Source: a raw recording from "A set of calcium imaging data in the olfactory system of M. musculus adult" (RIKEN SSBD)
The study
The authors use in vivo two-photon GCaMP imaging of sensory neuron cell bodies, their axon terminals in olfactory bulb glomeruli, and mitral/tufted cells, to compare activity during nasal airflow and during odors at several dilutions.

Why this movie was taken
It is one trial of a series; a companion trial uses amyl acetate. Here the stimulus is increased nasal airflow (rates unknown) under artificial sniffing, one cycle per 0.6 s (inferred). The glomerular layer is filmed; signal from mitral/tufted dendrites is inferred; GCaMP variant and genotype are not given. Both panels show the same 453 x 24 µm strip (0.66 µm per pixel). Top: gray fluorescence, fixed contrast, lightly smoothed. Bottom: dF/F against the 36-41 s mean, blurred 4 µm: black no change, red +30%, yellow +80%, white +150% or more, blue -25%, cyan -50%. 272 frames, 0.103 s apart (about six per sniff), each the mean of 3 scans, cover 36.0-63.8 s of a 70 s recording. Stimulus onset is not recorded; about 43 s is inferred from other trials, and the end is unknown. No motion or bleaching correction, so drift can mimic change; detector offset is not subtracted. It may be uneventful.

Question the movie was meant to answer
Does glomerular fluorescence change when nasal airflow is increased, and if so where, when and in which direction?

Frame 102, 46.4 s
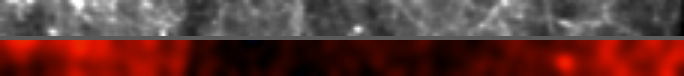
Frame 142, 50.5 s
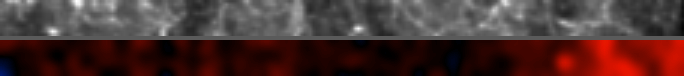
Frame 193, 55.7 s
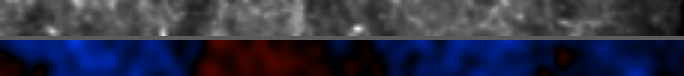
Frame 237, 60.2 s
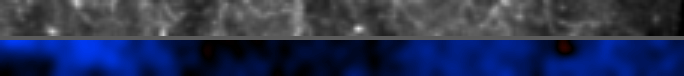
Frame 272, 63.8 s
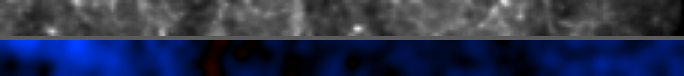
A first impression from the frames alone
Removing the stimulus exposes a long-lasting sub-baseline state in tufts that had already returned close to rest. Seen: from 47.5 to 55 s the far end sat only slightly above rest. From about 55.4 s it fell within 1-2 s to roughly 15-20% below its mean and stayed there for 8 s, with a smaller sniff ripple. The middle glomerulus stayed within about 3%. Inference: the near-rest level during stimulation may have been raised drive multiplied by reduced gain. When airflow returned to normal, ordinary sniffing then met an adapted pathway. If so, resting fluorescence is itself held up by tonic airflow-driven input, and the undershoot measures part of that input. The notes' comparison with the companion odor trial, which has almost no far-end undershoot, suggests that the stimulus type or its recovery matters. Local inhibition, depleted release, or focus drift remain possible.

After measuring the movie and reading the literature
Smell-centre activity dips after stronger nasal airflow ends
In one recording, the parts of a mouse's smell centre that had responded to about 12 seconds of stronger nasal airflow fell below their starting brightness when it ended and stayed low for at least 8 seconds, possibly from adaptation, although a changed airflow or a raised starting state cannot be ruled out.

The tests that would settle the cause cannot be run: there is no airflow trace, second airflow trial, stop-airflow trial, input imaging or reference dye. The companion odor trial partly counts against the favored cause.

What is seen is firm for one movie. Stronger airflow excited most of the strip from 43.2 s. The left tufts and right glomerulus rose, fell back to within about 4% of rest by 50-55 s, then at about 55.3 s stepped below rest within about a second and stayed there to the end. On the panel's own scale the left tufts sat 18% below rest, the right glomerulus 12%, the right end and margin 5-10%, and the middle glomerulus 2%. All 19 of 19 strongly responding bins dipped, against 5 of 15 others. The right end had not returned near rest first.

Processing could change the size but hardly the event. The detector offset makes panel percentages too small, while the gray panel's unknown black level gives 1.5-2.4 times larger ones. Three-scan averaging, 4 um blur and 8-bit display cannot make a territory-specific 8 s plateau. Shift was at most 0.07 um and fine structure was preserved. The excerpt stops at 63.8 s, so recovery is unknown, and the baseline is only 5 s and slowly declining.

Adaptation is the leading account, at about 45%. Dip depth follows how much each area lost during airflow (r = -0.92; -0.90 with split baselines), though few territories contribute and the right-end relation is unstable. Sniff ripple shrank in 7 of 7 responding areas. However, it also shrank in the barely dipping middle glomerulus, and a simple gain model matched both ripple measures in only 3 of 7 areas. After odor, the left lost more (50% versus 39%) but dipped just 3%, so loss alone does not set the dip across stimuli.

Two rivals stay serious. Airflow may have been reset below its first level, which explains the unrecovering plateau and the general ripple loss. Or this trial began in a raised state: its rest was 7-18% above the odor trial's in responsive areas, although the left tufts and right glomerulus still ended 12-17% below that reference.

The nearest opened paper, PMC13066794, already shows seconds-long suppression of responding mouse glomeruli after odor, and airflow-dependent resting activity is known in rats. What is left as new is the dip after airflow alone, in one trial; the likely source paper, Iwata et al. 2017, was not readable and may plot it.

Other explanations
1. Airflow settled below its original rate after the stimulus (about 25%). For: step, flat plateau without recovery, mean and ripple reduced together, ripple reduced even in the middle glomerulus, no dip after odor. Against: does not by itself give the relation to the amount lost, or the smaller dip at the strongly responding right end. No flow trace exists.

2. Raised starting state, or a lingering odor flushed out by high flow (about 25%). For: after linear matching on the middle, the odor trial's rest is 13% (left tufts), 7% (right glomerulus) and 18% (margin) below this trial's; its left-tuft ripple at rest is about half (3.5 versus 6.5); margin, right end and nearby gap end within 3% of odor-trial rest; brightness was already declining before onset. Against: left tufts and right glomerulus end 16.5% and 11.7% below that rest (gray scale), and amyl acetate suppresses the right glomerulus.

3. Local inhibition, release depression or afterhyperpolarization in mitral/tufted dendrites: possible sites of adaptation, not separable here. Subtractive inhibition plus nonlinear GCaMP could also shrink ripple.

4. Focus drift, motion or bleaching as main cause (about 5%). Against: negligible shift, preserved fine structure, middle within 3%, step timing. A general decline of 3-5% (gray scale) in middle, gap and bright spot may contribute.

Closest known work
Nearest, PMC13066794 (opened): mouse mitral/tufted glomerular dendrites, two-photon GCaMP6f; after odor offset the pattern is inverted and glomeruli excited by odor are suppressed for several seconds. Same: compartment, sign, duration, tied to responders. Differs: odor rather than airflow. Left as new: the same kind of dip after airflow alone, in one trial.
PMC4585128 (opened): 30 s of odor reduces later glomerular responses to 70% at 1 min with recovery by about 6 min, mainly peripheral. Same: long-lasting loss of gain. Differs: odor, test pulses.
PMC8474650 (opened): bulb output adapts more than input to repeated odor. Differs: odor.
PMC5719977 (opened): mitral responses to continuous odor fall to about 50% of peak. Differs: odor, mitral cells.
PMC3027679 (opened): in rats, deodorized airflow drives 12 of 45 mitral/tufted cells, and low flow cuts spontaneous rate from 41 to 24 Hz. Same: resting activity depends on airflow. Also fits rival 1. Differs: spikes; no after-effect of a flow increase in passages read; no rate change from basal to high flow.
PMC7378796 (opened): sniff-locking without odor, cites Iwata 2017.
PMC6597857 (opened): clean-air inhalation responses and suppression.
PMC2227320: tried, not in the collection.

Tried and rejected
Lateral drift, frame duplication and saturation: rejected. Defocus as main cause: rejected by fine structure and static-middle contrast. Linear extrapolation of the pre-stimulus decline: rejected because the fall is a step and then flat. Loss of sniffing: rejected, the 1.67 Hz ripple continues. Shared-baseline noise as the source of the dip-loss correlation: rejected by split baselines (-0.90). My earlier statements that the left dip was deeper than described and the right as deep as most of the left were withdrawn: they came from the gray panel's black level. My earlier idea that the odor trial fits a dip-follows-loss rule was also withdrawn. A quantified tonic-drive fraction was dropped because it depends on detector offset. Ten literature searches found no paper on a dip after increased airflow; an eleventh was refused.

